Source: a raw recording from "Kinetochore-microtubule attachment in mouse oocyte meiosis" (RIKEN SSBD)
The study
The authors ask how the stability of kinetochore-microtubule attachments is regulated in space and time during meiosis I, examining Aurora B/C kinase, PP2A-B56 phosphatase, BubR1 and Cdk1.

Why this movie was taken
It is one of a set of oocytes expressing mEGFP-BubR1, wild type or a mutant (the archive names 3A), collected to compare these forms. Which one this oocyte had is not recorded; the file name says "CAD", which is not explained. Left: confocal fluorescence, with mEGFP-BubR1 green and H2B-mCherry (chromosomes) magenta, a maximum projection of 17 planes 1.5 µm apart, so depth is lost. Right: transmitted light, middle plane only, so the panels need not match. The field is 30 µm (0.068 µm per pixel), so only part of the oocyte may be in view. There are 65 frames, about 15 min apart, from 0 to 958.5 min; 20 are missing and black. The stage at the first frame is not recorded. Whole-field jumps are probably microscope re-centring. Images are smoothed, gamma 0.8, with fixed contrast per channel; bleaching is uncorrected, and a weak channel can show mostly background.

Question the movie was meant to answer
Where is the BubR1 signal relative to the chromosomes, and how do both change over time?

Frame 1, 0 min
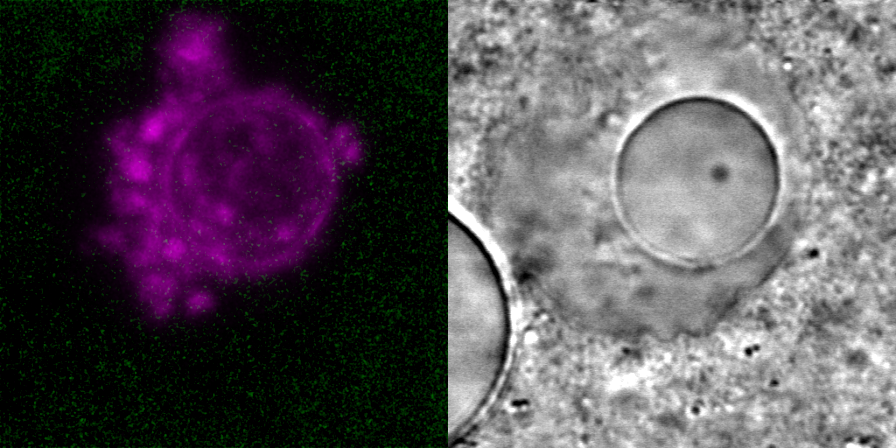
This is a fully grown mouse oocyte in or just leaving prophase I arrest, with its germinal vesicle contents still together. In transmitted light, a smooth, granule-poor nuclear region surrounds a nucleolus about 11 µm across. H2B-mCherry rims that nucleolus and forms clumps mostly along one side, the surrounded-nucleolus arrangement typical of meiotically competent oocytes, with condensation probably under way. The nuclear region has a ragged outline, so the envelope may be folding or starting to break down, but one optical plane cannot settle this. The second refractile sphere carries no chromatin and is probably an oil droplet left from microinjection.

In mouse oocytes generally, rising Cdk1 activity dissolves the envelope and nucleolus and condenses 20 bivalents. Microtubules then build a spindle without centrosomes, and early attachments are often wrong. Aurora B/C destabilises them; BubR1 recruits PP2A-B56 to kinetochores, opposing that phosphorylation so attachments can stabilise, and also serves the spindle checkpoint. The experiment follows where wild-type or mutant BubR1 sits as this unfolds.

For now, mEGFP-BubR1 is at background, with sparse specks and no convincing kinetochore foci. Either it has not been recruited yet, or too little has been made to detect.

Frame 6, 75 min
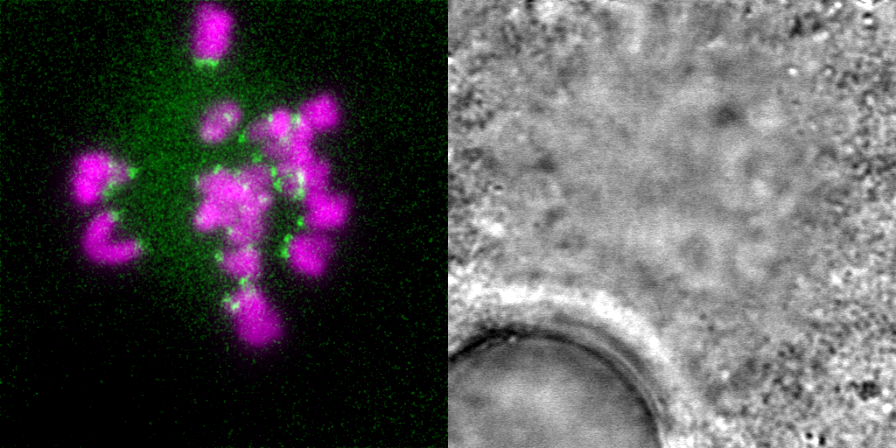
The oocyte has entered prometaphase I: its germinal vesicle and nucleolus have dissolved, and H2B-mCherry has compacted from diffuse clumps into bright, separate bivalents, some clustered. At 15 min the nucleolus and a fairly smooth nuclear boundary were still present, so the ragged outline I noted at 0 min was not breakdown under way. That happened in the unrecorded gap, presumably driven by rising Cdk1.

mEGFP-BubR1 now forms paired or clustered foci at the bivalents' edges, as expected for kinetochores that lack stable attachments. Many outer bivalents point their foci inward and their arms outward; one is bent into a V with both ends facing inward. This fits chromosomes pushed to the surface of an early microtubule ball while their kinetochores engage it, although microtubules are unlabelled. The diffuse BubR1 haze inside may mark that forming spindle region. This BubR1 form can therefore localise to kinetochores, but whether it brings PP2A-B56 with it is not visible.

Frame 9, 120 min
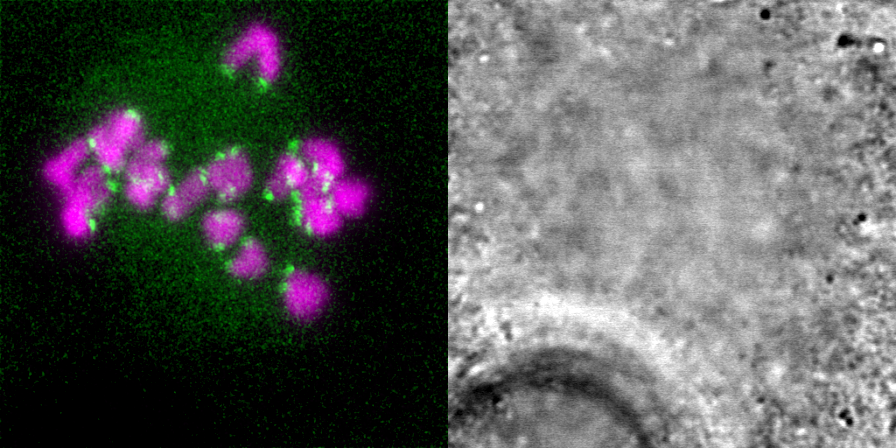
The bivalents are being gathered into a belt around the forming spindle, the arrangement that in mouse oocytes generally precedes a metaphase plate. The central clump loosened by 90 min, and most chromosomes now form an irregular band between two side clusters. The diffuse mEGFP-BubR1 haze extends on both sides of that band, supporting my earlier reading that it marks the spindle region. The microtubule ball is probably starting to elongate, but no poles are resolved.

One bivalent remains well off the band. Its two BubR1 foci sat close together at one end through 90 min; now they are about 2.5 µm apart on the ends of a V, still facing inward. Its homologous kinetochores may be engaging different microtubules, although rotation could also reveal the V. Several belt bivalents carry foci on opposite edges, hinting at early bi-orientation, which a projection cannot prove.

BubR1 stays on kinetochores, as expected while attachments remain immature; its persistence does not show whether PP2A-B56 is recruited.

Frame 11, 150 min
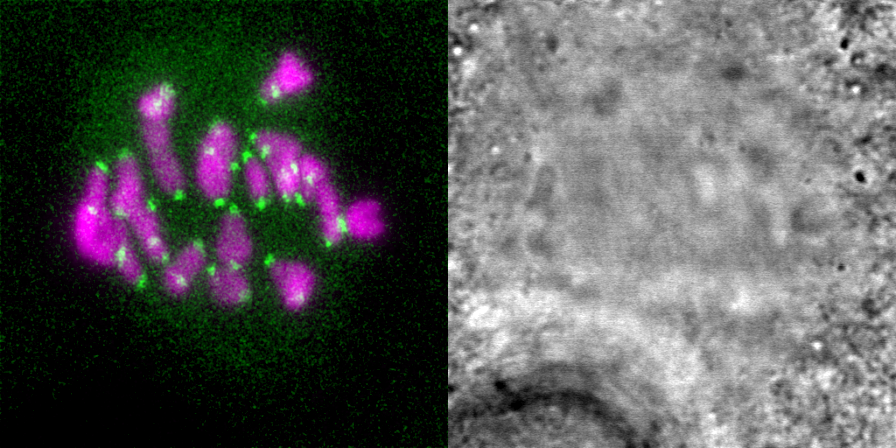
The bivalents are starting to stretch along a shared axis, suggesting that the spindle is becoming bipolar and pulling homologous kinetochores apart. At 135 min several were lengthening within a still irregular belt. By 150 min many lie roughly parallel, with mEGFP-BubR1 foci at or near opposite ends; one spans about 7 µm, although overlap could exaggerate that. This strengthens the earlier hint of bi-orientation, but whether these attachments are stable or end-on is not visible. In other mouse oocytes, many early attachments are still corrected later.

The belt has opened into a loose ring around a chromosome-poor centre, as expected if bivalents surround the spindle and are viewed obliquely. They are not yet a plate.

The outlying bivalent kept its V through 135 min, but now appears compact, with its foci close together at the inward end. Rotation or lost attachment could explain this, so its V did not mark lasting bi-orientation. BubR1 persists even on stretched bivalents, so this apparent tension has not yet removed it.

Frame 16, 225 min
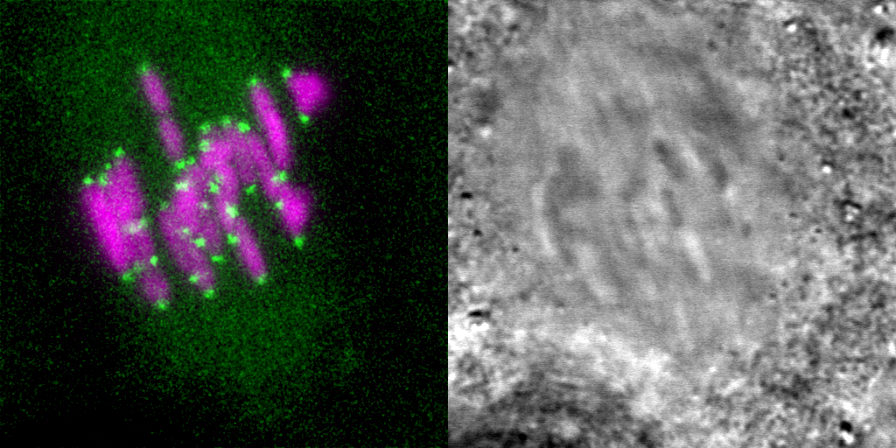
The spindle now looks convincingly bipolar, and most bivalents are under opposing pull, though they have not yet congressed to a plate. The shared axis became much clearer by 165 min and has since tilted, probably as the whole assembly rotated. Many bivalents carry mEGFP-BubR1 foci at opposite ends. One spans about 7 µm with a narrow waist, as expected if homologous kinetochores are pulled poleward while chiasmata hold the arms together. Bivalents remain staggered along the axis, although the group is more compact than at 180 min. The BubR1 haze extends beyond both sides, consistent with spindle elongation.

An outlying bivalent's foci were close to its inward side at 180 min; they now lie about 3 µm apart along the spindle axis, with its arms bulging outward. This suggests a peripheral chromosome bi-orienting, but its identity across the gap is uncertain.

BubR1 remains bright on stretched bivalents, so tension alone still has not cleared it; end-on attachment may be incomplete.

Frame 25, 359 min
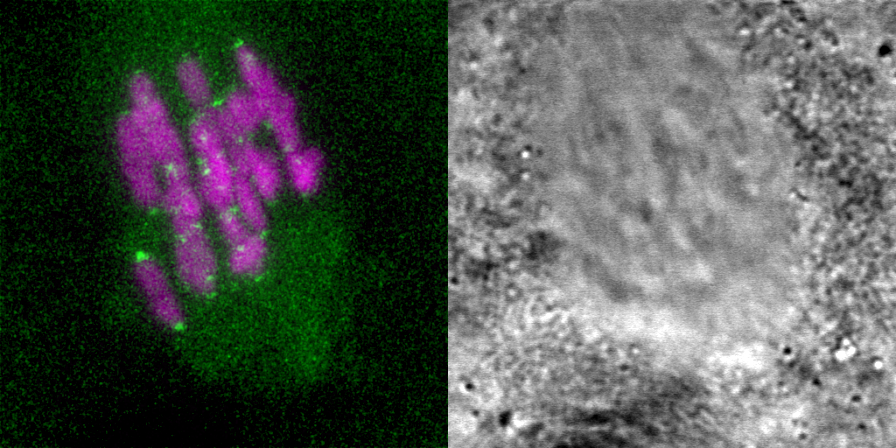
Kinetochores are now losing mEGFP-BubR1, as expected if many attachments are maturing from lateral to stable end-on. Foci were still bright at most bivalent ends at 240 min, were weaker by 300 min, and are faint or undetectable on many bivalents now. H2B-mCherry also dims, so bleaching may contribute, but the BubR1 haze in the spindle persists, favouring a real loss from kinetochores. Stretch came well before this loss, so attachment maturation, probably helped by falling Aurora B/C phosphorylation at kinetochores, may matter more than tension alone.

The outlying bivalent's probable successor reached the edge of the belt by 240 min, but congression remains incomplete. The belt tightened by 329 min, then looks staggered again, through either chromosome movement or rotation. Another bivalent sits apart toward one pole. Its kinetochore facing the belt keeps the brightest BubR1 focus, brighter than its partner's since 300 min, so its link to the far pole is probably less mature. Homologues have not separated.

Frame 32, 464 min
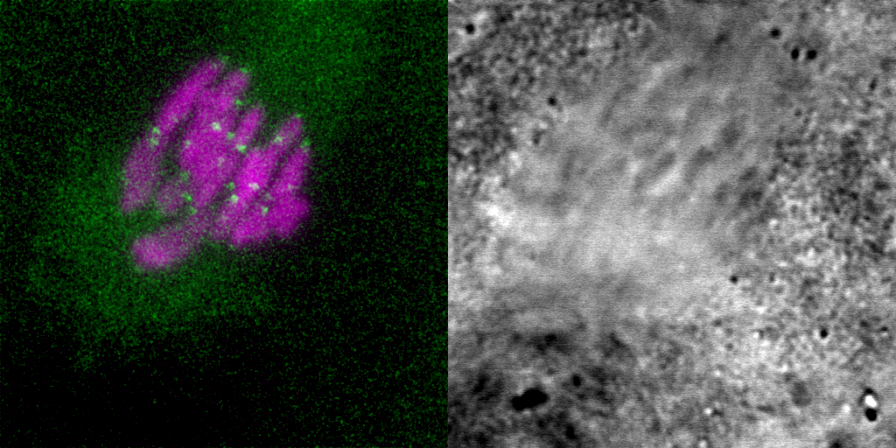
The spindle has drawn its straggler into the belt, so congression has advanced, though the bivalents still form a thick, staggered band rather than a thin plate. The bivalent near one pole moved alongside its neighbours by 374 min, its belt-facing kinetochore still brightest for mEGFP-BubR1. By 419 min no separate bivalent or comparably bright focus remains. That fits its link to the far pole maturing as it congressed, although its identity across the gap is uncertain.

Chromosomes spanned about 17 µm along the spindle axis at 359 min, including the straggler, but only about 14 µm by 434 min. The whole array then turned by nearly 40° by 464 min, carrying the BubR1 haze with it, so alignment was not lost. The shadow of the probable oil droplet beside one pole shifts the same way, so the surrounding cytoplasm, or the whole oocyte, may be turning rather than the spindle alone.

Small BubR1 foci persist at many kinetochores without a clear further decline. Loss has therefore slowed or stalled, perhaps because some attachments are still being corrected. Homologues remain joined, with no sign of anaphase; checkpoint activity itself is not visible.

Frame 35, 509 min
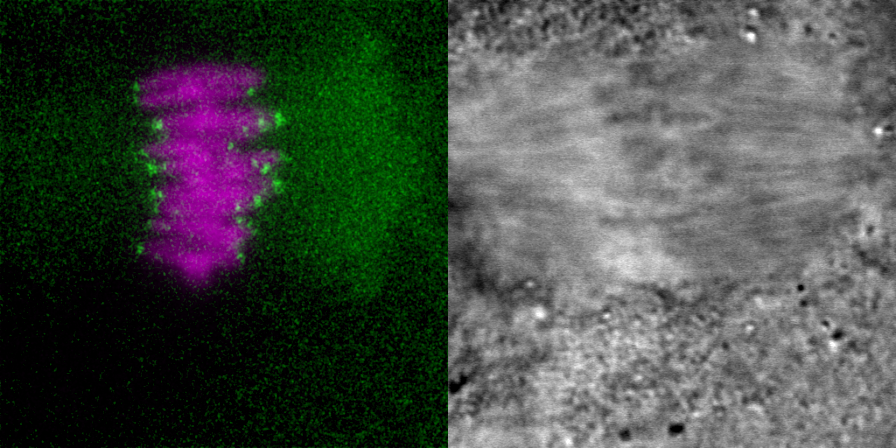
The oocyte has reached a metaphase I-like arrangement: its bivalents now lie side by side in one band across the spindle, with homologous kinetochores facing opposite poles. The band spans roughly 11 µm along the spindle axis at 479 min and 9 to 10 µm at 509 min, while the axis keeps turning. Some of the earlier stagger was therefore probably oblique viewing, although chromosomes may also have aligned further.

mEGFP-BubR1 foci line both pole-facing edges, the strongest pattern of bi-orientation so far. The side-on view makes them stand out, but they are slightly weaker than at 464 min, so there is no sign of fresh recruitment; BubR1 has not cleared either. Some end-on attachments may still be incomplete, or this BubR1 form may be retained unusually long.

In transmitted light, long parallel fibres, probably microtubule bundles, run through a granule-poor spindle. BubR1 haze now fills mainly one half-spindle. The half next to the probable oil droplet is the dimmer one, yet that same half was slightly the brighter at 434 min, before the array turned. A reversal during rotation points to depth tilt or shading by the droplet more than to a built-in polarity of the spindle. Homologues remain joined.

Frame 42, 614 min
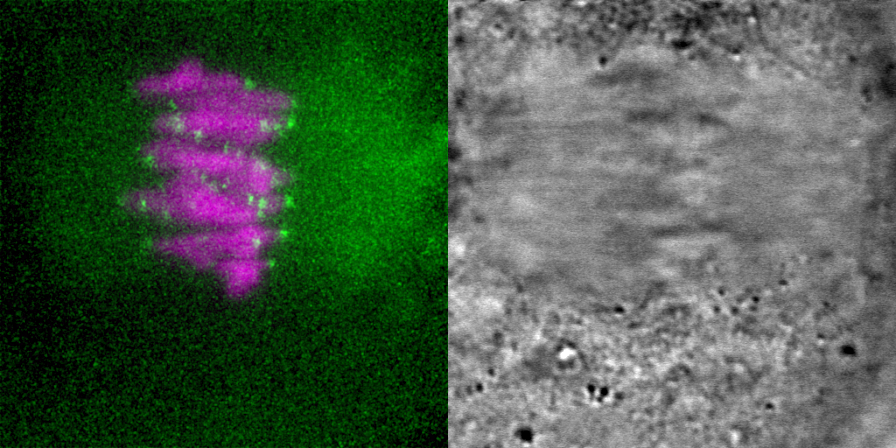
The oocyte remains in metaphase I with its bivalents stretched pole to pole, but its plate is unsettled on both sides. By 584 min a compact, rounded chromosome bulges toward the pole on the side with more BubR1 haze, and a thin chromosome reaches about 3 µm out toward the other pole. The first sits closer to the plate at 599 min and both are barely distinguishable at 614 min. They were probably bivalents whose pull became unbalanced and which then re-congressed, although rotation or overlap could mimic this.

The spindle is also nearing the cell surface. No cortex lay within about 15 µm of the plate on the hazier side at 554 min; by 614 min it faces that pole roughly 14 µm from the plate. This fits the spindle migration that precedes anaphase in mouse oocytes, though usually 4 to 7 hours after envelope breakdown (PMC6168559) rather than the nine and a half reached here. Rolling of the oocyte or a changed plane could contribute.

mEGFP-BubR1 foci persist at many kinetochores, with no further clear loss since 509 min; checkpoint signalling remains unseen. Diffuse BubR1 brightens in the cytoplasm and both half-spindles, mostly between 554 and 584 min, and H2B-mCherry brightens over the same period, reversing its long decline. Shallower imaging near the cortex explains both better than new BubR1 protein, though synthesis is not excluded.

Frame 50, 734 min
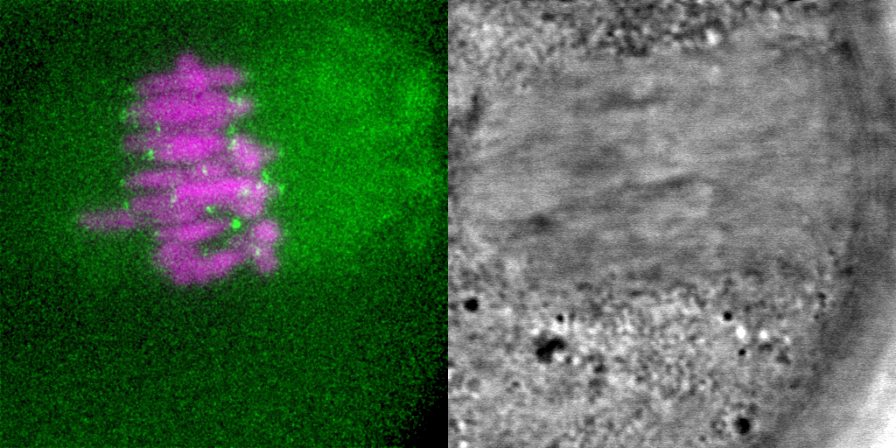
The oocyte is still arrested in metaphase I, roughly 11 to 12 hours after envelope breakdown, and its alignment is insecure. At 629 min a thin chromosome again reaches about 3 µm from the plate toward the pole with less BubR1 haze. No such projection shows at 719 min, yet a similar one is back within 15 minutes. One or more bivalents are probably pulled off balance repeatedly, though rotation may hide some excursions.

Rounded chromosomes also sit at the opposite edge from 644 min onward, so re-congression there was probably incomplete. At 734 min a gap beside them holds a bright mEGFP-BubR1 focus. A trailing kinetochore with a loosened attachment is possible, but no such focus stands out at 719 min and others nearly as bright have appeared at 584 and 704 min, so it may be only a brief overlap of kinetochores.

Most bivalents remain stretched and joined. The cortex now lies about 14 µm from the plate, close against the hazier pole; at 554 min it was beyond 15 µm. Re-centring cannot change that distance, so the spindle has probably migrated, unless the oocyte rolled or the focal plane shifted. Its arrest is therefore not simply a failure to reach the cortex. Poorly attached kinetochores could be sustaining checkpoint arrest, but overexpression or imaging stress could also delay anaphase.

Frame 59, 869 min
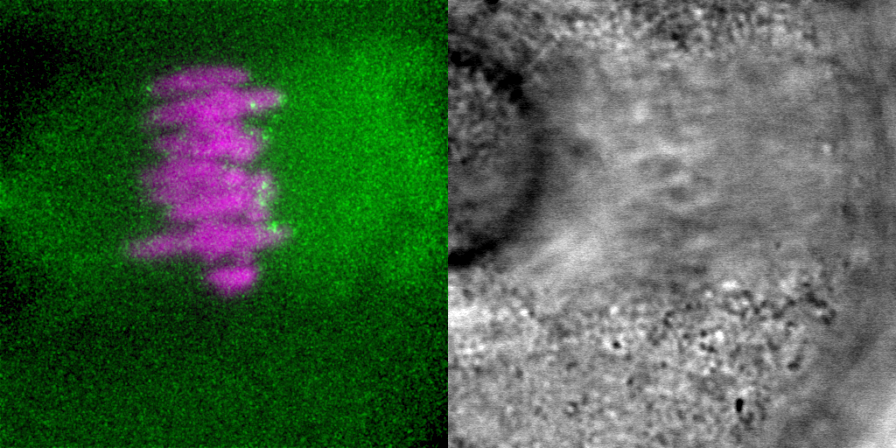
The oocyte can still bring a stray bivalent back to its plate, but it has not entered anaphase about 13 to 14 hours after envelope breakdown. The rounded chromosomes on the hazier side protrude farther at 749 min and have largely rejoined the plate by 779 min, yet another bulges there at 809 min. A bright mEGFP-BubR1 focus lies near them at 749 min, and one of similar brightness marks the same edge at 779 min, so their return brought no clear loss of BubR1.

Alignment elsewhere is still imperfect. Bivalents reach toward both poles by 839 min, several tipped with BubR1; one apparent bivalent spans about 10 µm at 869 min, indicating strong opposing pull unless two overlap. Another compact chromosome lies at the plate's lateral edge.

BubR1 foci have become sparse on the side away from the cortex by 869 min, close to the level of the haze, and are only slightly weaker on the cortical side. Kinetochore loss or optical degradation could explain this, since a large sphere, probably the injection oil droplet, is again beside that pole, as it was until about 550 min. Whether it disturbs the spindle is unclear.

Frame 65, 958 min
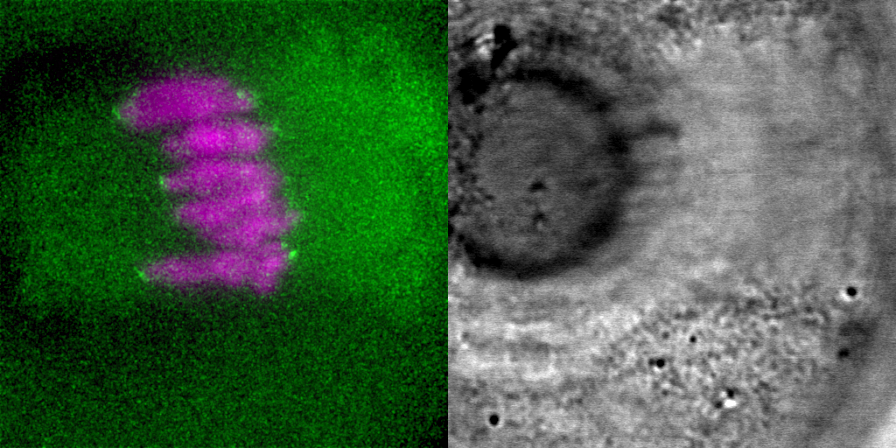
The oocyte ends the recording still in metaphase I, about 15 hours after envelope breakdown and well beyond the 7 to 9 hours reported for anaphase I in mouse oocytes (PMC6168559). Its homologues remain joined, although tension keeps rearranging the plate. Bivalents stretch and retract, including a thin extension toward the cortex at 944 min that is mostly gone by 958. The compact chromosome at the plate's lateral edge is drawn against a long neighbouring bivalent and can no longer be distinguished, through alignment or overlap.

Kinetochores lose more mEGFP-BubR1. On the cortical side the foci weaken clearly by 884 min and stay weak, while the haze beside them changes little and H2B-mCherry dims only modestly. A few clear foci remain at 958 min on both sides, including at bivalent tips away from the cortex. This second decline may mean that more attachments have matured, though bleaching or scattering by the droplet could add to it. It is not followed by anaphase. In mouse oocytes one bivalent can keep the checkpoint active (PMC3220673), so a few unstable kinetochores might suffice, but BubR1 presence alone cannot show that.

The plate has become slanted as the probable oil droplet advances roughly 6 µm and overlaps that half-spindle in outline. It may be deforming or obstructing the spindle, but could lie at another depth. It is not a newcomer, having lain near the spindle until about 550 min, so neither its arrival nor its absence settles the cause of the arrest.

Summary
This mouse oocyte resumed meiosis, built a bipolar spindle and aligned its bivalents, but did not separate homologues by 958 min. Its germinal vesicle was intact at 0-15 min and had broken down by 75 min, when condensed bivalents carried strong kinetochore mEGFP-BubR1. In mouse oocytes generally, Cdk1 drives this transition, and BubR1 recruits PP2A-B56, which opposes Aurora B/C; whether BubR1 must sit at kinetochores to stabilise attachments is disputed (PMC7072534). Here the bivalents formed a belt around the probable spindle by 120 min and stretched along a shared axis from 135-150 min, indicating increasing bi-orientation. Kinetochore BubR1 weakened between about 225 and 359 min, probably as attachments matured, but did not disappear. A straggler joined the belt by about 419 min, and a metaphase I-like band was clear by 479-509 min. Between 554 and 704 min the gap between spindle and cortex narrowed, so the spindle probably migrated. From 584 min individual chromosomes repeatedly left the plate and largely returned. After about 839 min kinetochore BubR1 fell again, yet the oocyte was still in metaphase I about 15 hours after envelope breakdown.

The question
The movie answers this partly. Location is clear: mEGFP-BubR1 is undetectable on chromatin at 0 min, then sits as foci at bivalent edges at 75 min, at or near opposite ends of stretched bivalents at 150 min, and along both pole-facing sides of the plate at 509-614 min. A diffuse pool also occupies the spindle region; its later brightening in the cytoplasm comes with brighter H2B and is probably mostly optical. Over time, foci are strongest around 180-225 min, about half as bright by 359 min, roughly steady or slightly weaker to about 840 min, and few and faint by 884-958 min, while the bivalents align without separating. H2B falls much less during both declines, but bleaching, depth projection and missing frames leave the extent uncertain. Which BubR1 form this is, and whether it recruits PP2A-B56, cannot be judged.

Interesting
First, bivalents stretched by 150 min, but BubR1 weakened only after about 225 min. Tension may be insufficient to clear it, with end-on attachment needed as well. I am fairly sure of the order, less of the cause. Measuring inter-kinetochore distance and BubR1/H2B ratios in 3D, then fixing for cold-stable microtubules, would test this.

Second, this oocyte lost much of its kinetochore BubR1 and probably brought its spindle to the cortex, yet did not divide. Two other oocytes of the set, recorded in the same way, separated their homologues at about 420-465 min; a third had not by 943 min. Imaging alone therefore need not block anaphase, but the BubR1 form in each is unknown. A few unstable bivalents could be sustaining a checkpoint; confidence is low to moderate. Faster 3D tracking with labelled Mad2, plus Mps1 inhibition to see whether anaphase follows, would test this.

Third, from 464 min the half-spindle that later faces the cortex held more BubR1 haze. The other half was slightly the brighter at 434 min, so the asymmetry reversed as the array turned, and the probable oil droplet lay beside the half that became dim. Tilt or shading is therefore likelier than real polarity; confidence is moderate. Tubulin and pole markers in full 3D, in droplet-free oocytes, would distinguish these.

